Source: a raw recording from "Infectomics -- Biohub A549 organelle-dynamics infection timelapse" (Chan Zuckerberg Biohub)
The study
Live A549 human lung adenocarcinoma cells carrying a fluorescent organelle reporter are imaged in 3D over time on Mantis, a label-free and light-sheet fluorescence microscope, under three conditions: uninfected, Zika virus (MOI 5) and Dengue virus (MOI 5). The collection was made to follow organelles during infection. Nobody chose this field for what it shows, so it may be uneventful.

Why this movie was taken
It is one of 12 uninfected control fields (wells B1 and B4), here well B1, with no virus or vehicle added. Top panel: fluorescence, green = SEC61B (endoplasmic reticulum). A magenta viral sensor is listed, but this well shows only background there, so its cells appear to lack it. Bottom panel: label-free phase of the same field, one plane. 50 frames, 30 min apart, from 4 h to 28.5 h after the other wells were infected (taking the archive's 'hours post perturbation' as the first frame). 0.170 µm per pixel. Fluorescence is a projection that may not span the cells' whole depth, shown at gamma 0.7 with fixed contrast; the brightest parts can saturate. Bleaching, drift and focus are not corrected. Fields of one well can overlap.

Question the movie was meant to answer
Without virus, what do the endoplasmic reticulum signal, cell shape and cell number do over about a day, as a baseline for the infected wells?

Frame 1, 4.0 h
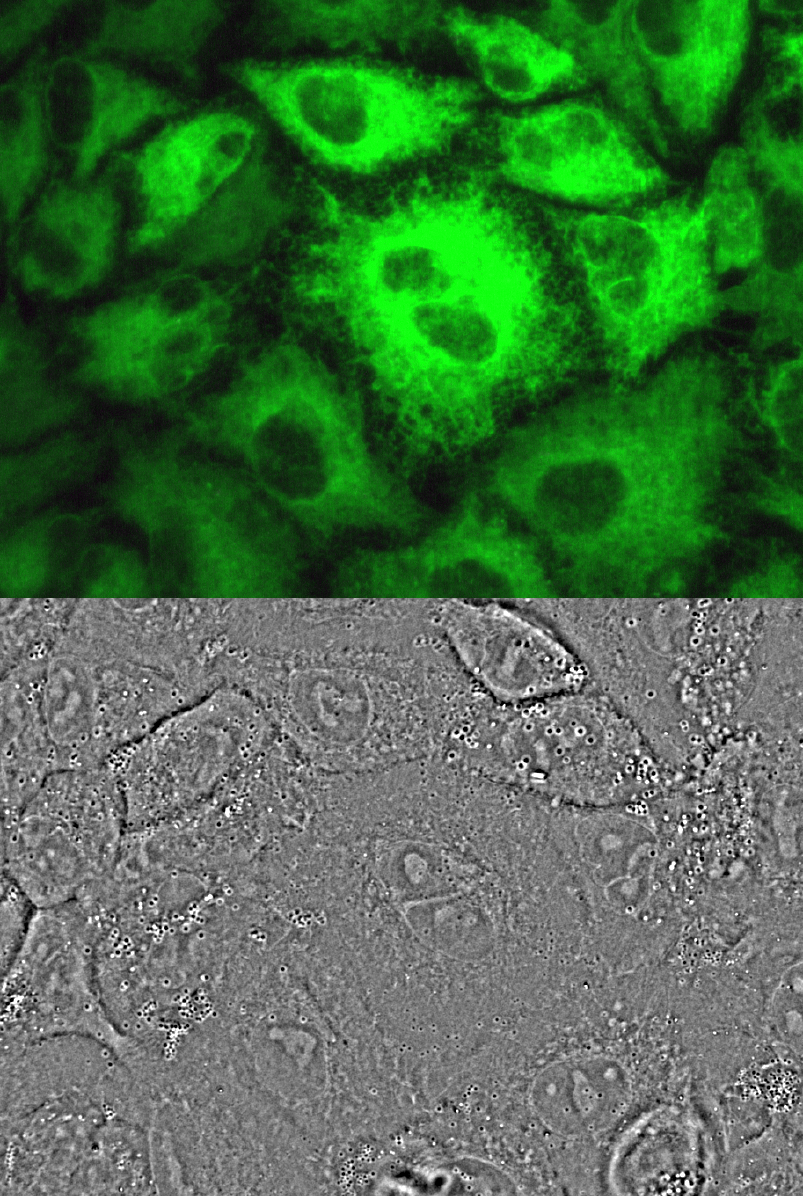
These are uninfected A549 cells, a lung adenocarcinoma line, spread as a nearly continuous sheet. Their reporter, SEC61B, is a tail-anchored subunit of the translocon, the channel that passes new secretory and membrane proteins into the endoplasmic reticulum (ER), so it marks ER membrane. In other work, Zika and dengue viruses remodel this membrane into replication sites; this well asks how much the ER, cell shape and cell number change without them.

The cells look to be mostly in interphase: nuclei exclude the reporter, nuclear envelopes, which are continuous with the ER, form thin rims in several cells, and phase shows prominent nucleoli. The large central cell has dense ER around its nuclei, probably stacked sheets and packed tubules in thicker cytoplasm, thinning into an open tubular network at its flat margin. It holds two nuclei, probably from failed cytokinesis or fusion, and its right-hand neighbour has two nuclei or one lobed nucleus. Reporter level differs severalfold between cells, more likely from uneven expression than from ER amount alone, although cell thickness contributes. Refractile granules, probably lipid droplets or endolysosomes, cluster in some cells. A few cells have strong phase edges, suggesting thicker, less spread bodies, but none shows a clear mitotic figure.

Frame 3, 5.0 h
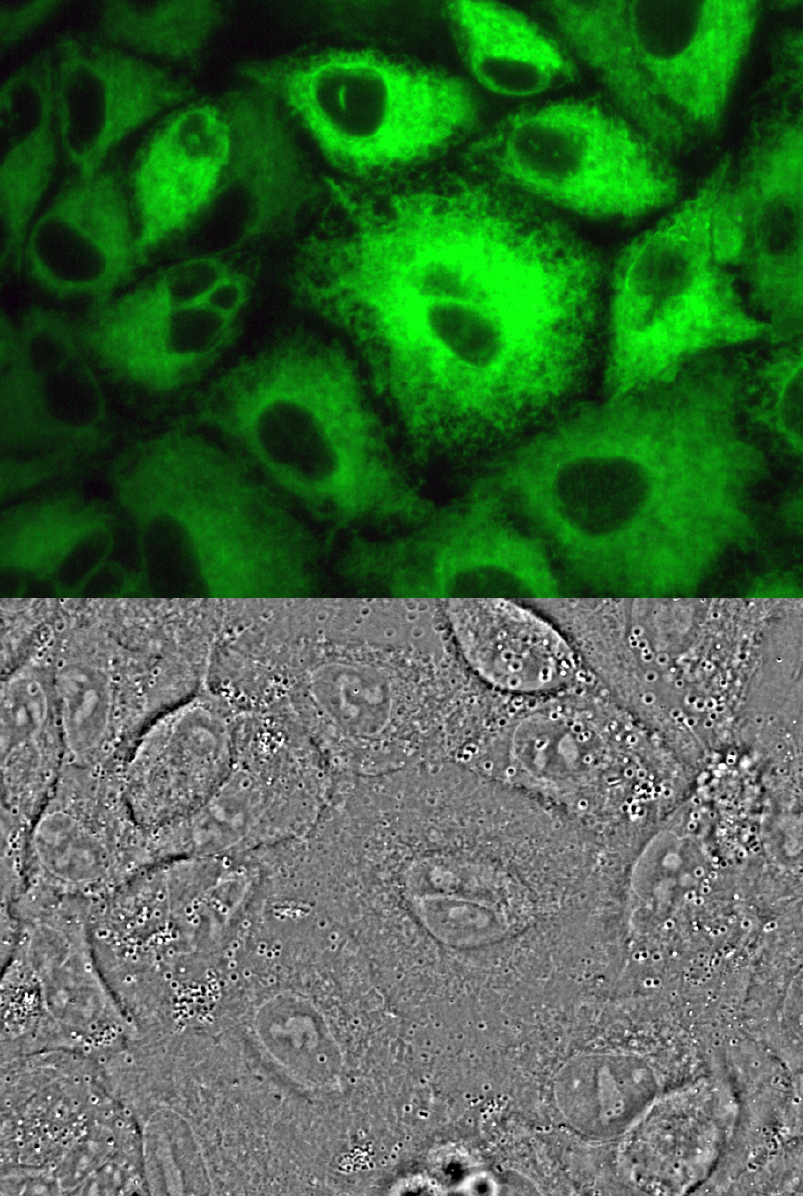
The sheet stays in interphase, but its cells are shifting against one another. The central cell's right-hand neighbour has drawn its near edge and nucleus away, most clearly by 4.5 h, and extends a pointed process on its far side. This fits actomyosin-driven retraction and migration with adhesion turnover, leaving only sparse ER between the two cells. Its nucleus now looks like one elongated body in phase, favouring the lobed-nucleus reading over two nuclei. Beside it, refractile granules have gathered into a compact cluster, probably as a granule-rich cell contracts.

The central cell keeps both nuclei and its dense-to-reticular ER gradient. Nuclear envelopes now divide a left-hand cell's nuclear region into several compartments, probably lobes or micronuclei, while a SEC61B-positive line inside the nucleus of the cell above the centre is probably an envelope fold. Many nuclei look darker and sharper, more likely a focal change than ER remodelling. No cell visibly divides.

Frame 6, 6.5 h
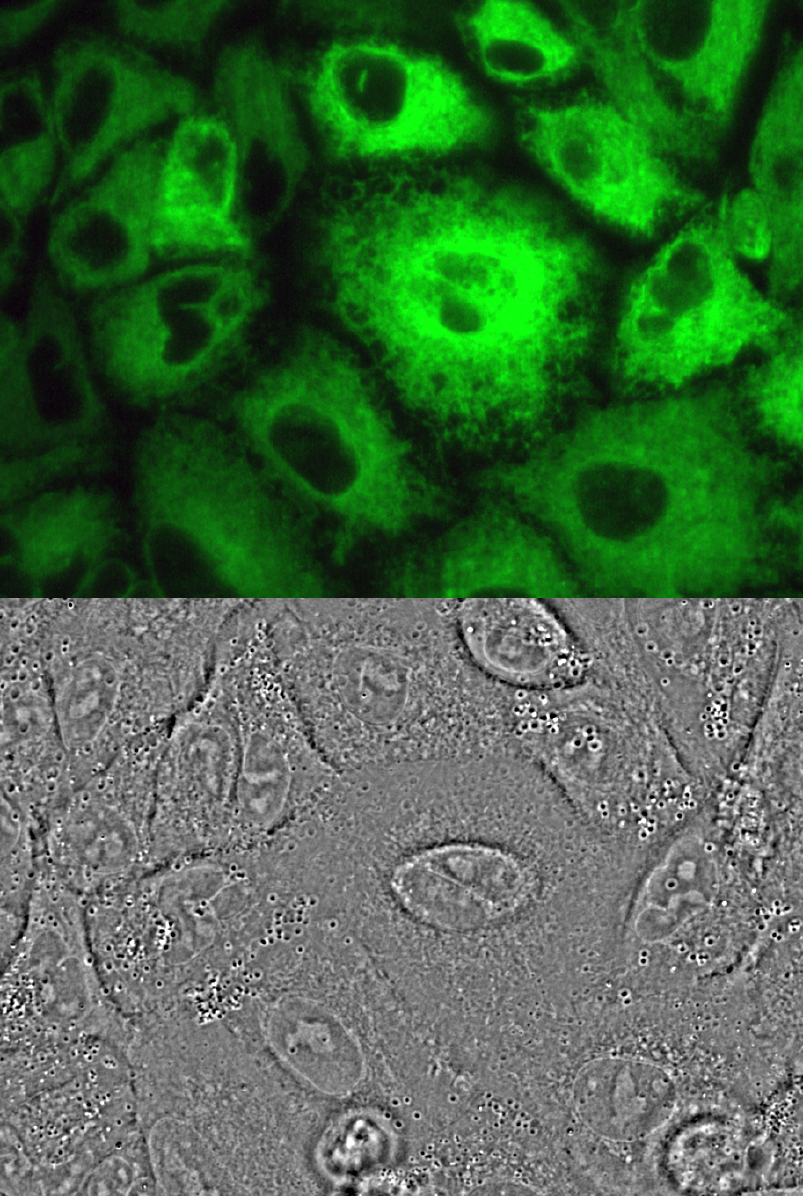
The sheet keeps rearranging without a visible division, and the clearest changes are in cell thickness and nuclear shape. The reporter-bright cell at upper left loses its strong phase edge and its nucleoli become visible, so it has probably flattened and spread. At the lower right, a textured body becomes rounder and more refractile by 6.0 h. No matching SEC61B change appears, so it probably lies above the imaged ER; it could be entering mitosis or dying, and no chromosomes settle which.

The central cell's two nuclei are now pressed into a lens-shaped pair with ER partly covering them, probably from cytoskeletal forces or a focal shift. Its peripheral network persists. The right neighbour's nucleus shows a large and a small compartment, so my "one elongated body" was too simple: it is lobed or carries a micronucleus. The left-hand cell's compartments now partly join, favouring lobes. The granule cluster overlaps a small, compact SEC61B-positive body, probably a contracted cell or fragment.

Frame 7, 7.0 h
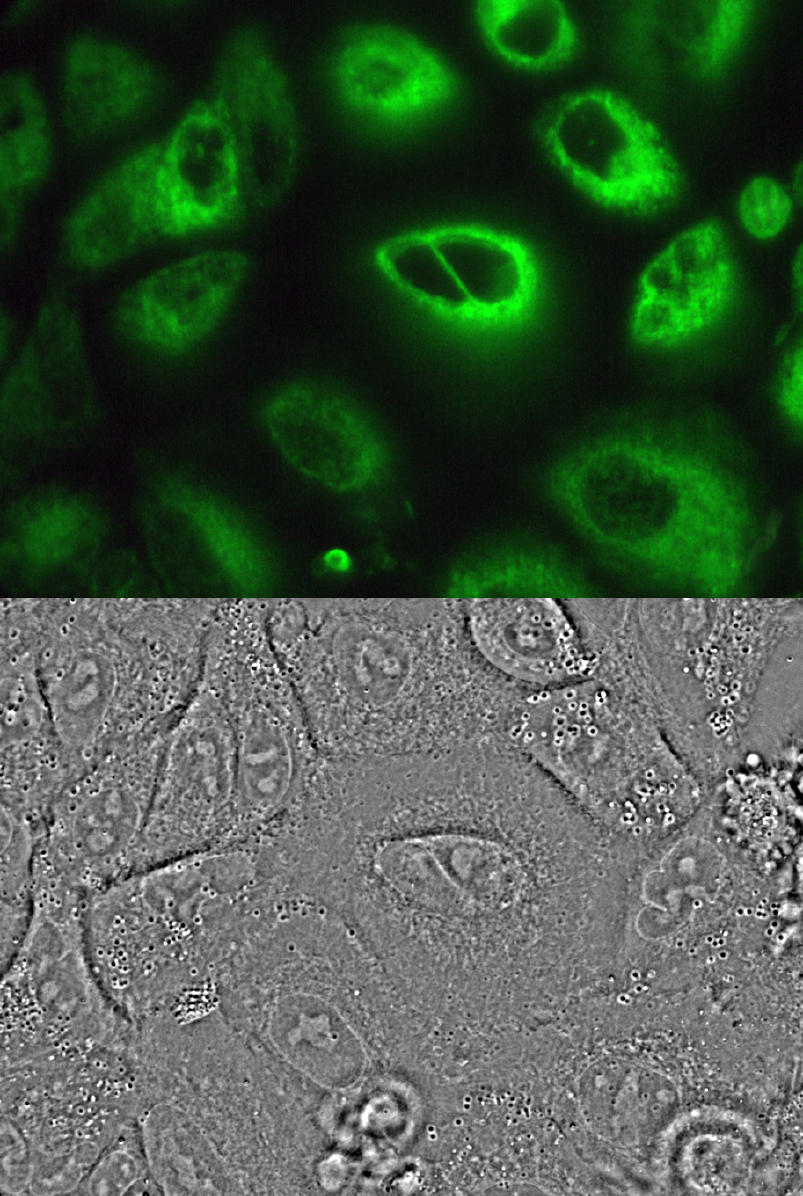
The ER has probably not collapsed: the fluorescence now samples a higher level in the cells. Flat peripheral networks vanish across the field in one interval while phase still shows broadly spread cells, so SEC61B loss at the margins should not be read as ER retraction or falling expression. Only the thicker perinuclear domes remain in focus. In the central cell, a bright ER collar encloses both nuclei, and a thin SEC61B-positive line between them marks their tightly apposed envelopes. The ER I described as partly covering these nuclei at 6.5 h was therefore probably beneath them. The right neighbour's nucleus is deeply notched in phase, supporting a lobed nucleus.

Separately, the granule-rich body at the right edge becomes a larger, rough, bleb-like mass, and the refractile body at the bottom becomes a cluster of rounded pieces, one with a bright SEC61B ring. Both suggest contracting or dying cells shedding ER-containing blebs, but nothing here proves apoptosis. No division is visible.

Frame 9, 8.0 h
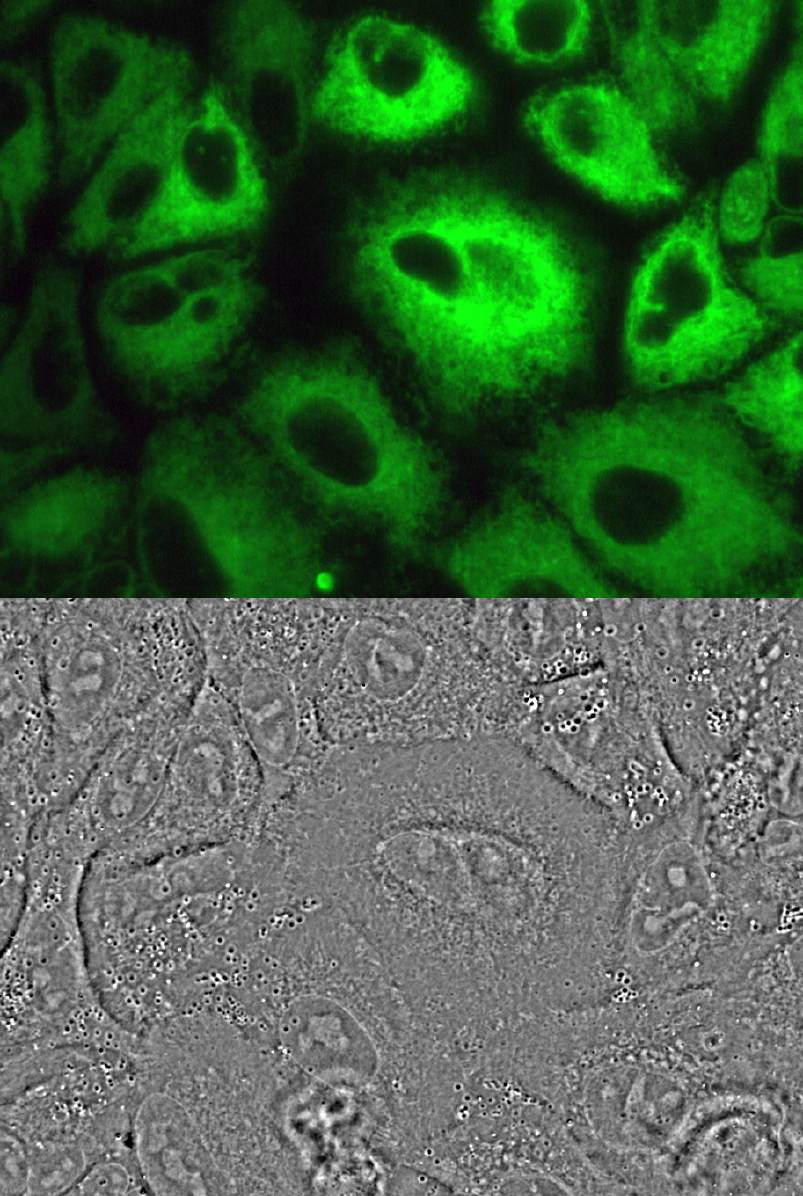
The peripheral ER returns as the fluorescence samples lower in the cells, supporting the earlier reading that it had not collapsed. SEC61B-positive cytoplasm widens across the field over two intervals while phase shows little matching spreading, so this is not evidence of ER growth or induced expression. In the central cell, ER progressively covers the right nucleus while the left stays clear, so the two nuclei probably sit at different heights, with ER beneath the right one.

The right neighbour's two nuclear compartments, separated by envelope at 7.5 h, now join through a broad neck, strengthening the lobed-nucleus reading. The left-hand cell again shows three compartments, so micronuclei remain possible there.

The right-edge mass loses its prominent bleb-like outline and its compact SEC61B body persists, making terminal apoptosis less certain than I suggested; bleb retraction or a focal shift could explain this. The bottom cluster stays rough and refractile, consistent with debris or a dying cell. No division is visible.

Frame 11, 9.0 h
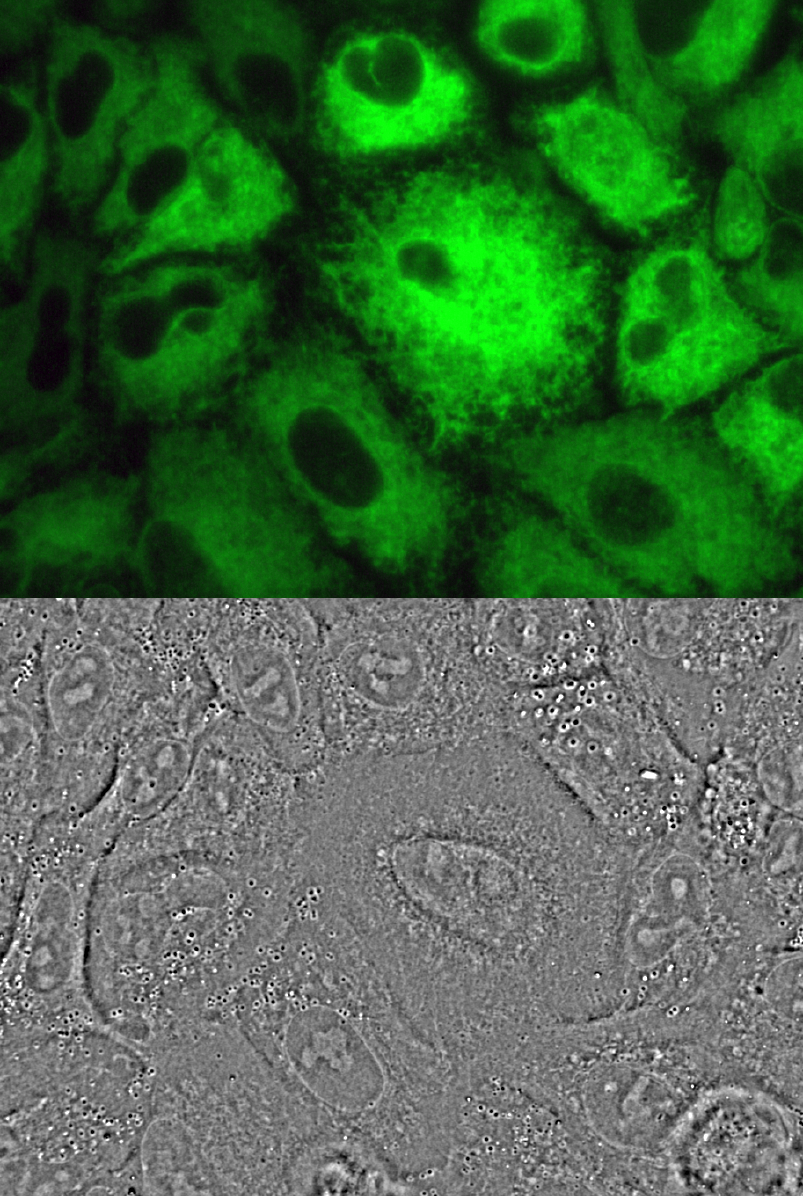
The cells keep their ER organisation, and most of the apparent ER expansion again comes from sampling nearer their bases. In the central cell, ER hides the right nucleus and narrows the left one, and ragged tubules appear at the margin; phase shows the same broad cell body and paired nuclei, so this is not ER growth. The right neighbour's nucleus separates into two compartments at this lower level but was joined higher up, fitting lobes connected over a basal cleft. The curved SEC61B line in the top cell's nucleus persists across levels, favouring a deep envelope fold.

The reporter-bright upper-left cell does change shape: its strong phase edges fade and its outline widens, probably as it spreads again after a temporary contraction.

The rough bottom body rounds up, moves toward the field edge and loses its SEC61B ring from view, so it is probably loosely attached debris or a dying cell. No division is visible.

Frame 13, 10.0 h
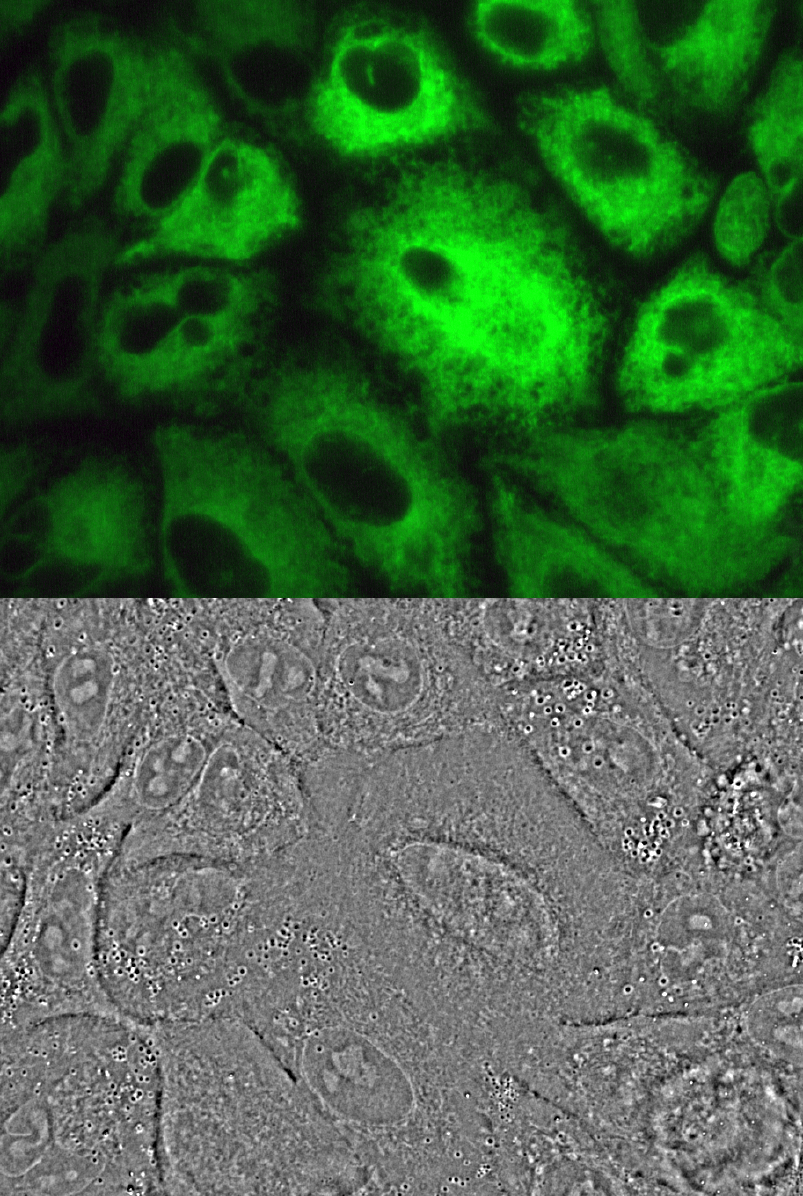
The sheet keeps adjusting its contacts and cell shapes without a visible division. Below the central cell, neighbouring cells slide apart, leaving sharper phase borders and narrow SEC61B-poor seams, probably through junction remodelling and uneven traction. The reporter-bright upper-left cell largely keeps the wider outline it gained by 9.0 h, even as a strong phase edge returns beside it, so its spreading has held over this hour and the edge probably reflects local thickening where cells meet.

In the granule-rich cell at upper right, many granules collect at the end facing the right-edge body, probably through microtubule-based transport, though cell shape change could also carry them. Its nucleus emerges as the fluorescence samples higher again, so this is not ER clearing. The right neighbour's lobes join at 9.5 h, then a small compartment separates again, consistent with a deep cleft.

Against this trend, the lower-right cell's nucleus disappears into diffuse SEC61B signal as a rough, round body covers it in phase. Nuclear displacement or overlying ER is likelier than envelope breakdown, because the cell stays spread and shows no chromosomes.

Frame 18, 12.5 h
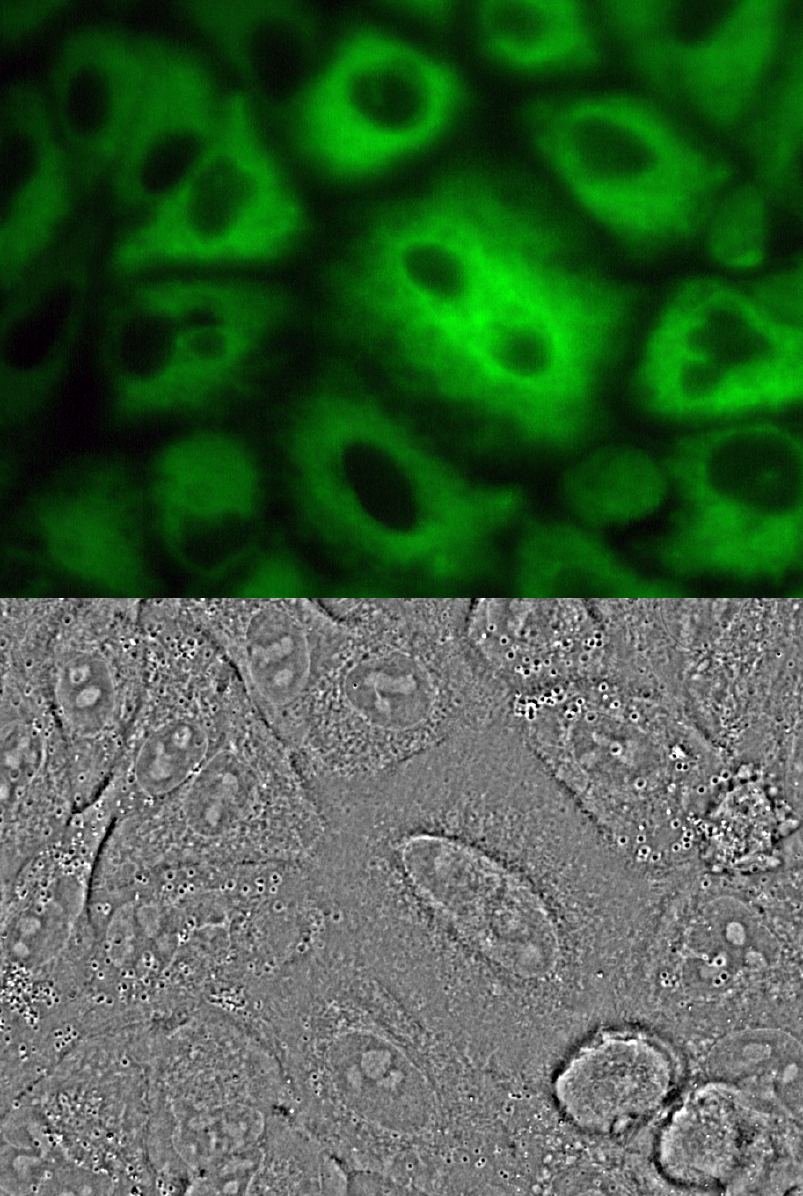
Cells in this uninfected sheet are now dividing. At 10.5 h the spread cell at lower left has retracted into a thick, sharp-edged body: phase shows a bar of condensed chromosomes across its middle, and SEC61B is cleared around it and bright on both sides, as expected when mitotic ER is kept out of the spindle. By 11.0 h a smaller cell with a rimmed nucleus remains, and its probable sister lies beneath it along the expected division axis, partly cut off by the field edge. The upper daughter has largely flattened by 12.5 h. The visible part of the mother's nucleus was smooth at 10.0 h, but by 12.0 h SEC61B lines divide this daughter's nucleus into compartments, so its envelope has probably closed around unevenly clustered chromosomes.

At lower right, the faint nucleus returns at 10.5–11.0 h, supporting overlying material rather than envelope breakdown at 10.0 h. The cell then contracts by 12.0 h with no distinct nucleus, and two rounded bodies lie side by side at 12.5 h. This is probably cytokinesis, although no chromosomes are visible and one body could be the earlier overlying one.

The central cell's right nucleus reappears at 11.5 h while the peripheral tubules stay sharp and the nuclear pair is long and narrow, so the nuclei have probably moved apart. Blur at 12.5 h hides the peripheral ER, so its absence is not remodelling.

